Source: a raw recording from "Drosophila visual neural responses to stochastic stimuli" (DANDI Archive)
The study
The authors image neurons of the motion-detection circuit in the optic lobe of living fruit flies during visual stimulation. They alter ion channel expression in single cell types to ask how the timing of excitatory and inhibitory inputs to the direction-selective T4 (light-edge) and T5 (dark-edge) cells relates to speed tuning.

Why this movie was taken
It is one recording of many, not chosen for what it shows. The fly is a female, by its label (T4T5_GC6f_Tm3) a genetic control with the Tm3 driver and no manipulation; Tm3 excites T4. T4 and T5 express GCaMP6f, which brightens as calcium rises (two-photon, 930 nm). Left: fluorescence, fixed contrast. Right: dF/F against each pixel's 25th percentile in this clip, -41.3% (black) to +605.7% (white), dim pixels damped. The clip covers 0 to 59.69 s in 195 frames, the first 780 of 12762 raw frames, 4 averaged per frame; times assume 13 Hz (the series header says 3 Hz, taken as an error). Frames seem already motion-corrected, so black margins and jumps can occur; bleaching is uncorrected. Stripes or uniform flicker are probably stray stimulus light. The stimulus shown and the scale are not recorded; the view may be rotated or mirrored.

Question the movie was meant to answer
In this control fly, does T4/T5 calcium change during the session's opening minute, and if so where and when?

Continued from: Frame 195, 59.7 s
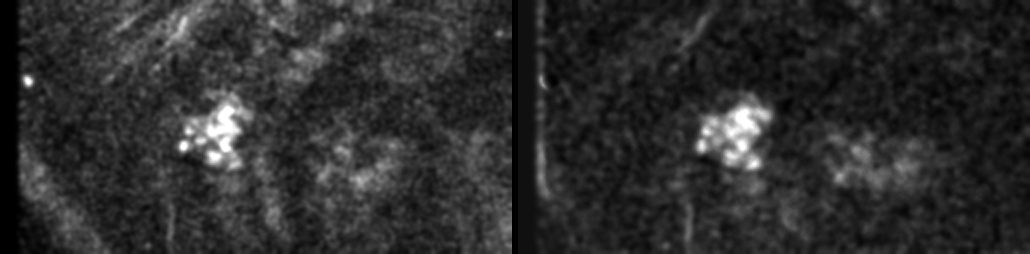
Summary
T4 and T5 combine offset excitatory and inhibitory inputs so that motion in their preferred direction depolarizes them and admits calcium, which GCaMP6f reports. Over the minute, mostly quiet neuropil passed through five discrete calcium episodes, peaking about every 11–12 s.
- 0–7 s: baseline.
- 7.4–14.5 s: upper processes brightened, activity ran up one curved band from the lower edge (10.8–11.7 s), then passed to a branched process, a knobbed neurite and a distant cluster.
- 22.2–26.5 s: a smaller episode; an oblique process, then a run up the same band (23.4–24.0 s).
- 30.2–36.5 s: scattered build-up, then the reverse order: distant site, knob, branched patch, and a run down the neighbouring band to the lower edge (34.5–35.4 s).
- 45.8–49.8 s: a second smaller episode, also in reverse: distant site, gap, neighbouring band downward, oblique process last.
- 52.3 s to the end: build-up, then the first run again, still active at 59.7 s.

An even haze, equal outside the labelled tissue and so stray stimulus light, rose in the first, third and fifth episodes, fell in the second and fourth, and was steady in between. Four other control flies show the same time course, and three of them also reverse their activity order between episodes. A repeating sequence of light and dark edges, moving one way and then the other, is therefore the likeliest cause. T4 would dominate the larger, brightening episodes and T5 the smaller, dimming ones. Small sideways shifts blur weak changes, and the strongest dF/F values reach the display limit.

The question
Yes: T4/T5 calcium clearly changes, locally and briefly. Strong, local rises peak near 12.0, 23.5, 34.5 and 47.1 s and are still climbing at 59.7 s, in two neighbouring curved bands, across the dark gap, in upper processes and in an oblique process. Between episodes the cells return to baseline; the uniform 30–45% rise at 14–21 s and 37–45 s is stray light, not calcium.

The movie does not directly show the stimulus, its directions, the layers or which cell type responds; these are inferred from the stray light, the order of activity and other work. One control recording also says nothing about Tm3's contribution or speed tuning.

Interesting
1. Neighbouring bands, opposite runs. One band carried activity away from the lower edge (11, 23 and 59 s), the band beside it carried activity toward that edge (35 and 47 s), with only partial overlap. Adjacent lobula plate layers with opposite preferences would explain this (PMC5582866). Fairly sure of the pattern, unsure of layer identity. Test with opposite moving edges and layer-specific drivers.

2. Brightening and dimming use different fibres. Upper parallel processes were active in brightening episodes, and a fine oblique process clearly only in the two dimming ones, while the bands served both. T4 and T5 fibres converging on shared layers could give this. Moderately sure. Test by labelling T4 or T5 alone.

3. Repeat after 48 s. The run at 10.8–11.7 s recurs at 58.8–59.7 s in the same place and order, including late activity across the gap. Fairly sure, but it is one repeat. Test by analysing the remaining raw frames against stimulus logs, plus darkness controls.

4. Weak activity before strong. Scattered, moderate signals came 2–4 s before strong drive in the third and fifth episodes. An edge entering the view, cells with different receptive fields or spontaneous activity could cause them. Low confidence. Test with receptive-field mapping and voltage imaging.

